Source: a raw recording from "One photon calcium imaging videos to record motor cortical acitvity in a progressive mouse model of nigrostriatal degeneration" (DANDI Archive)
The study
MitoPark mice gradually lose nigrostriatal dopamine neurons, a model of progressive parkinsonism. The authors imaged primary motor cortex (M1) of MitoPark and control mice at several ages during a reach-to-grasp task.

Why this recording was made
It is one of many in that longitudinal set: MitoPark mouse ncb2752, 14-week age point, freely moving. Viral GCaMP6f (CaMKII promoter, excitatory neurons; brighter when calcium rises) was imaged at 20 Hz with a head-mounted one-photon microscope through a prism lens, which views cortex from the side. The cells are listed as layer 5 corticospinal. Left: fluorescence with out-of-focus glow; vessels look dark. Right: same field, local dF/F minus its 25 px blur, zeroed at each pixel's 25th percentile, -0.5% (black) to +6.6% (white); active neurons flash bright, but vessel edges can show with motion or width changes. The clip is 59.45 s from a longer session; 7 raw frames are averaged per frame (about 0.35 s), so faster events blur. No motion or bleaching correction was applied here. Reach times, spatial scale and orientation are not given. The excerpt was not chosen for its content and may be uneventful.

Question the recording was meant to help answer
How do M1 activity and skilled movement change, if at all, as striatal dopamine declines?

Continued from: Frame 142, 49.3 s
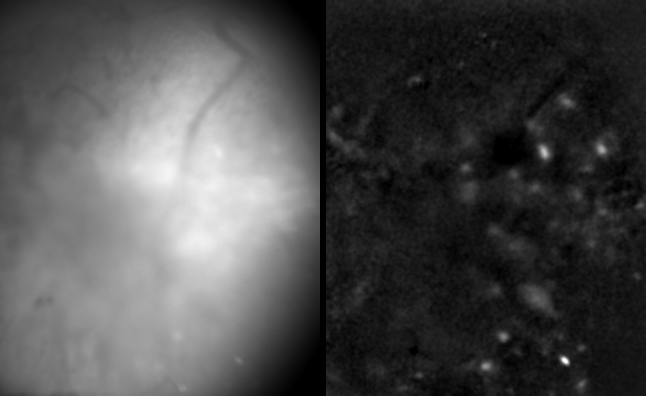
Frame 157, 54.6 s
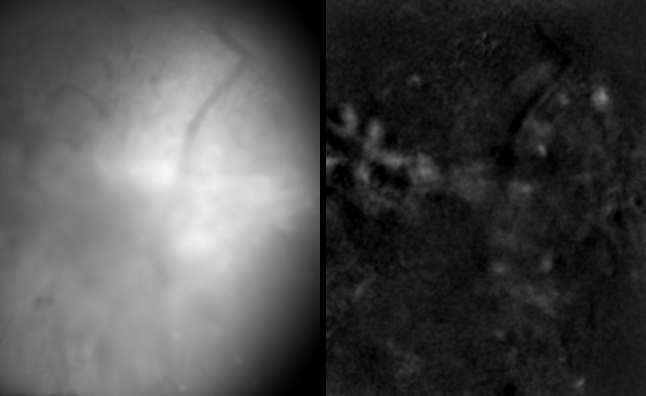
This patch of M1 makes one more brief, grouped burst around the vessel and then drops toward one of its quieter states. From 50.4 to 51.1 s the dominant neuron and the soma beside the upper vessel strengthen together, while two softer signals across the vessel and a small cell below its tip also rise. The dominant cell stands out in raw fluorescence, so partly shared drive probably triggered real calcium entry. The small cell fades by 51.8 s, and a compact signal across the vessel peaks at 52.1 to 52.5 s, with only weak signals below the tip. The two strong cells dim gradually to 54.6 s, suggesting tapering firing.

The bottom-margin neurons also wind down, almost disappearing by 53.9 s, and the elongated lower patch becomes diffuse. Not all cells quieten: one toward the far edge, beyond the upper vessel, appears by 53.9 s and brightens.

At 54.6 s the branching pattern opposite intensifies as the vessel darkens, favouring tissue movement over widespread firing. The dark zone shrinks as neighbouring somata dim, supporting background subtraction as a contributor.

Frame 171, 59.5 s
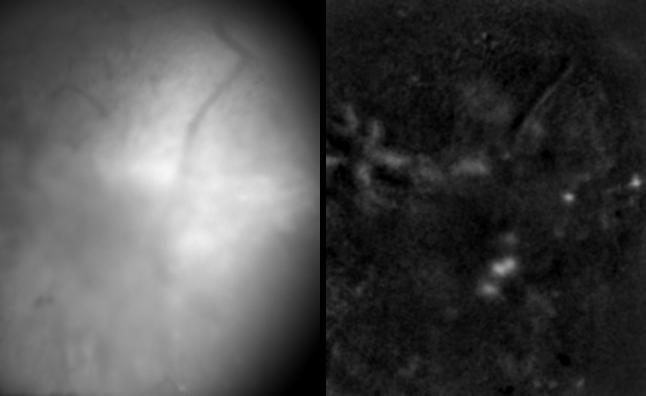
Activity recovers from the quiet state through a broad, weak recruitment, then narrows to a few strong neurons. By 55.3 s the lower group lights as several soft spots, and by 56.3 s cells toward the far edge and across the vessel have joined, while the far-edge cell that was brightening at 54.6 s fades. One of the far-edge cells, brightest at 56.0 s, sits where a soma fired at 48.6 s and is probably the same neuron. The mottling opposite has collapsed by 55.3 s, so rising, partly shared excitatory drive explains this spread better than movement.

By 57.0 s three compact somata stand out. The one between vessel and far edge peaks at 57.7 s, visible in raw fluorescence, then dims over almost 2 s, fitting a burst that tapers. The cell at the vessel's tip is almost gone by 59.5 s. The lower soma persists and gains close neighbours at 58.8 and 59.5 s, perhaps through shared local input.

The vessel line and mottling return by the end. The new far-margin spot nevertheless lies where a far-edge cell was fading as the clip began and survives realignment, so it is probably that neuron firing again. Across the clip, a small and changing set of cells carries the activity; this alone cannot reveal a dopamine effect.

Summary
M1 pyramidal neurons, listed here as layer 5 corticospinal cells, turn cortical and thalamic input into spikes sent toward the spinal cord. Spiking admits calcium, which GCaMP6f reports. Through the minute a small and changing set of neurons carried the activity, and several places returned to it again and again.

One bottom-margin cell peaked near 4 s and decayed, and then a separate bottom-edge cell climbed to about 11.5 s and declined slowly until after 20 s. A large, blurred cell across the vessel surged near 13 s and faded by 16.4 s. The broadest recruitment built from about 23 s to 26 s, then narrowed to fewer, stronger neurons near 27 s. A far-margin cell peaked at 32.5 s; far-edge cells strengthened from 32 to 34 s, followed by the lower group at 35 s, the second broadest episode. Activity fell by 39.5 s except at the bottom margin, rebounded abruptly around the vessel at 40.2 s, regrouped there at 48 and 51 s, quietened by 54 s and partly recovered from 55 s.

Staggered onsets suggest shifting, partly shared excitatory drive. Tissue movement recurred and left some signals uncertain, but the field-wide shifts stayed below one pixel, too small to create most of the compact somata.

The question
This movie does not answer the question. It shows that excitatory M1 neurons in this 14-week MitoPark mouse can still be strongly and selectively active: compact somata stand out at 13.6, 29.4 and 40.6 s, some also in raw fluorescence. Activity had not simply fallen silent.

Whether it is reduced, excessive or disorganised cannot be judged from it. A same-age control clip and this mouse's 18-week clip also contain many separate, recurring calcium events, but one clip per mouse cannot separate genotype from movement, expression or image quality. Dopamine was not measured, and without reach times neither skill nor movement-related firing can be assessed. Vessel lines and edge patterns, as at 13.6, 40.6 and 59.5 s, also show that motion must be corrected before activity is compared.

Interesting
1. Calcium often declines slowly. Half the signal is typically lost in about 1.2 s, but the bottom-edge cell needed more than 6 s. Since other cells here fall faster, such a cell was probably still firing. The typical value was about 0.8 s in the control clip, 1.15 s in this mouse at 18 weeks, and from about 0.5 to 1.3 s in three other 14-week MitoPark clips. Mice therefore overlap, and the slowness is no evidence of stressed neurons. Test: record spikes with imaging in both genotypes.

2. Some neurons re-enter the active set. One bottom-margin site peaks five times, at about 4, 20, 29, 41 and 55 s, in the same place to within about a pixel or two, and each peak is smaller (13.5, 9.7, 4.6, 2.7 and 2.1% above local baseline). Another peaks seven times with no such decline, so bleaching alone does not explain it. Confidence is high that the sites recur, and low on why one weakens. Test: register and segment the full session, then compare recurrence with shuffled data and reach times.

3. Grouped recruitment sometimes coincides with tissue movement (about 13, 40 and 47 s), but the broadest episode built as those patterns faded (24–25 s). Body movement may accompany only some ensembles. Confidence is low. Test: align motion-corrected traces with video and accelerometer data, using a calcium-insensitive fluorophore as control.

4. The large vessel is narrowest and palest near 14 s and about 7% wider and darker after 30 s, following the broadest recruitment. Darkening together with widening fits dilation better than defocus. In awake mice, cortical arteries dilate with neural activity during locomotion [PMC7556878]. Confidence is low: there is one episode, the change is below one pixel and the vessel type is unknown. Test: average vessel width around many recruitment episodes.

